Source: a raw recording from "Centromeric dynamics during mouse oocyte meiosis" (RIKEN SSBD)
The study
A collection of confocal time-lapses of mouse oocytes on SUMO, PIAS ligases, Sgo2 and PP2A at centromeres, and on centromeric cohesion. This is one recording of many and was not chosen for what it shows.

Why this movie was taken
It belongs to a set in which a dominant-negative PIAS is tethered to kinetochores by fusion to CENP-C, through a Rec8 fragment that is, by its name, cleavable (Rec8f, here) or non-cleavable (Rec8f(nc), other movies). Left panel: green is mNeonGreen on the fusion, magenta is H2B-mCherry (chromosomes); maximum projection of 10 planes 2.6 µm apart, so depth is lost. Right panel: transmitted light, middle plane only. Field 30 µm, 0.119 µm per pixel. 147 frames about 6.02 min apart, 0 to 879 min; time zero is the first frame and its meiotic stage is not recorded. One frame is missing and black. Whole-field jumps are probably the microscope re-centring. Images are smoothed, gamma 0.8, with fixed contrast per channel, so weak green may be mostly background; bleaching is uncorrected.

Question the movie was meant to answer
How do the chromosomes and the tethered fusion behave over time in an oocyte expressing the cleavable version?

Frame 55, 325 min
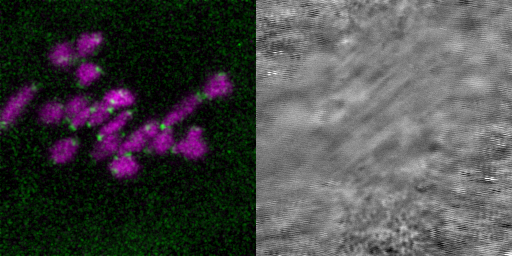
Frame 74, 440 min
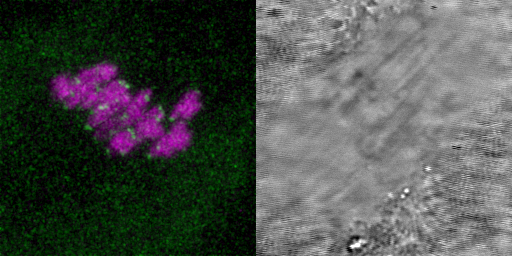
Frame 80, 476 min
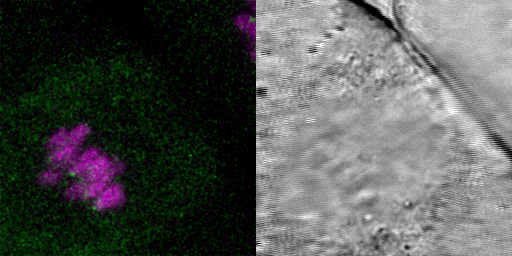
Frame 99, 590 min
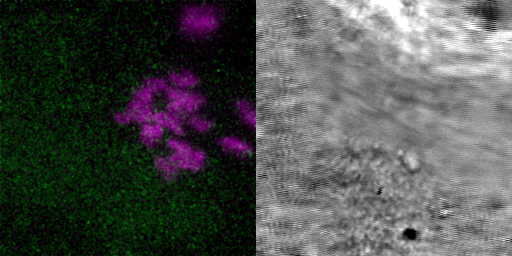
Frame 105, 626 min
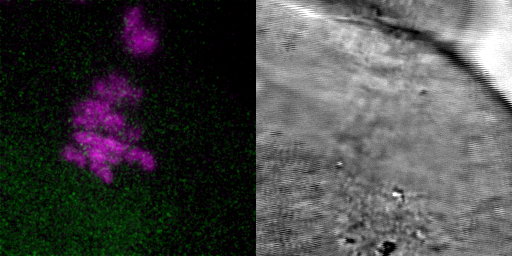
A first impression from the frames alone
Fusion leaves kinetochores within the one interval in which homologues separate, but not completely. The frames show distinct fusion foci, many near bivalent tips, at 452 min; the notes record them as clear at 464 min. At 470 min they are at noise level. At 476 min the retained set has only a few faint specks, although H2B there is bright. The inferred reading is that separase cuts the Rec8f linker, releasing tag and PIAS together. The remnant matters because it suggests some fusion escapes cutting, perhaps because Sgo2-PP2A protects a linker lying inside the centromere. Depth loss at 470 min and weaker CENP-C binding at anaphase remain alternatives. One sister cleavable oocyte is noted as losing only part of its signal.

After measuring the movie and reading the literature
Kinetochore tag dims at anaphase, then returns
In this mouse egg a fluorescent protein tethered to kinetochores by a cleavable linker dims sharply as paired chromosomes separate but brightens again within about an hour, and the few comparison eggs do not settle how much of the dimming comes from cutting of the linker.

What cannot be tested comes first: these files have no separase inhibition, no tag on the CENP-C side and no separate planes. The cause of the dimming is therefore inferred.

What is seen is clear in this one oocyte. The fusion of mNeonGreen and dominant-negative PIAS forms bright kinetochore foci on the metaphase I plate. As homologues separate between frames 78 and 79, focus height falls to about 0.2 of metaphase, then 0.4-0.5 for three frames. Total H2B is conserved. Residual foci exceed every one of 60 off-chromatin nulls, so the loss is not to noise level. One measure disagrees about depth: at frame 80 integrated green on the retained set is about half the plate's, as expected with no loss, before falling at frames 81-82.

The first reader stopped too early. The foci return to 0.88-1.16 of metaphase by frames 87-91, plainly visible at frame 90. A fixed fraction shielded by Sgo2-PP2A does not explain that.

The comparison with other oocytes is mixed. A drop this deep is seen in 1 of 3 cleavable oocytes; L49 drops moderately (0.39-0.58) and L56 little (0.78). Among three non-cleavable oocytes L21 has no dip, L5 a weak one, and L11 0.50 on one set and 0.90 on the other, with still lower values on sets cropped by the field edge. Focus height thus overlaps between linkers.

Two orderings favour cutting. At the first separated frame green per H2B is below metaphase in 3 of 3 cleavable and above it in 3 of 3 non-cleavable oocytes. The telophase rise is smaller in 3 of 3 cleavable (1.05-1.3) than in 2 of 2 non-cleavable (1.7-2.0). Both were noticed afterwards and would occur by chance 1 time in 20 and 1 in 10. Against them, L56 joins the non-cleavable range two frames later, and meiosis II levels overlap fully, so lasting release is not shown.

Maximum projection of planes 2.6 µm apart could produce part of both phases: stretched chromosomes spread foci between planes, and compacted ones gather them. Conserved H2B argues against simple loss of chromatin but does not exclude this for small foci.

Partial cutting over linker-independent changes remains the best reading (about 65%). Refilling with uncut fusion is a speculation, encouraged only by CENP-C mobility in interphase DT40 cells. Tag loss at anaphase I through separase is already known from CPAR-1 in C. elegans and Rec8 sensors in mouse oocytes. The probable source, Ding et al. 2018 (cited), could not be read and likely designed this release. The value is a modest caution about this tether.

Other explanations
1. Linker-independent dimming and brightening (chromosome stretching and compaction, depth, 2.6 µm plane spacing, general CENP-C change) as the whole explanation: about 35%. For: the telophase rise occurs in 5 of 5 oocytes followed, 2 of them non-cleavable; L11 dips to 0.50 on one set, and its edge-cropped sets, excluded because under 2000 pixels, read about 0.3 by the same arithmetic; meiosis II values overlap. Against: the two orderings above.
2. Remnant protected by Sgo2-PP2A (first reader): about 10%. Needs a Sgo2 or PP2A perturbation, absent from the movies opened. Against: the remnant is not constant but returns to metaphase level.
3. Cutting incomplete because the fusion is overexpressed or separase is active only briefly: about 30%, a form of the best explanation; expression cannot be compared because contrast was set per movie.
4. Bleaching: rejected as cause of the drop, since signal recovers under continued imaging.
5. Loss of focus at frame 79: not sufficient, as H2B total is conserved and focus height stays low through frame 86; it may deepen the frame-79 minimum.

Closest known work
Nearest: PMC4412405 (opened at passages). C. elegans oocytes lose GFP::CPAR-1 from chromosomes at anaphase I, to 0.04 of prometaphase against 0.85 in a mutant; attributed to separase. Same: tag loss at separase timing. Differs: near-complete loss of a natural substrate; no recovery in the passages read.
PMC12017502 (opened at passages): H2B-anchored Rec8-mNeonGreen and Scc1 sensors are cut with the same timing in mouse oocyte meiosis I. Differs: anchored on chromatin, not through CENP-C.
PMC12436617 (opened at passages): separase sensor and re-inhibition after anaphase I.
PMC8629431 (opened at passages): centromeric REC8 is cleaved in meiosis I, pericentromeric REC8 protected.
PMC8942963 (opened at passages; abstract): CENP-C mobile in interphase, immobile in mitosis, in chicken DT40 cells.
PMC9656630, PMC8013787 (opened at passages): background.
Left as possibly new: only the return of the CENP-C-tethered fusion after its drop, seen with both linkers in part and possibly optical.

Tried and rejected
Summed green per H2B as sole measure: rises with compaction in both constructs, so it is reported beside focus height. Threshold-based focus counts merge on compact sets and were dropped. Partial sets under 2000 pixels were excluded; this removes low values from non-cleavable L11, while a half-cropped L49 set (0.34) was over that size and is now set aside as well. L5 could not be followed (chromosomes out of view about frames 90-102). Cytoplasmic rise from released tag: no clear change, but not a fair test. Cleavable L31 and non-cleavable L16 not opened (limit of five). Onset frames were chosen by eye.

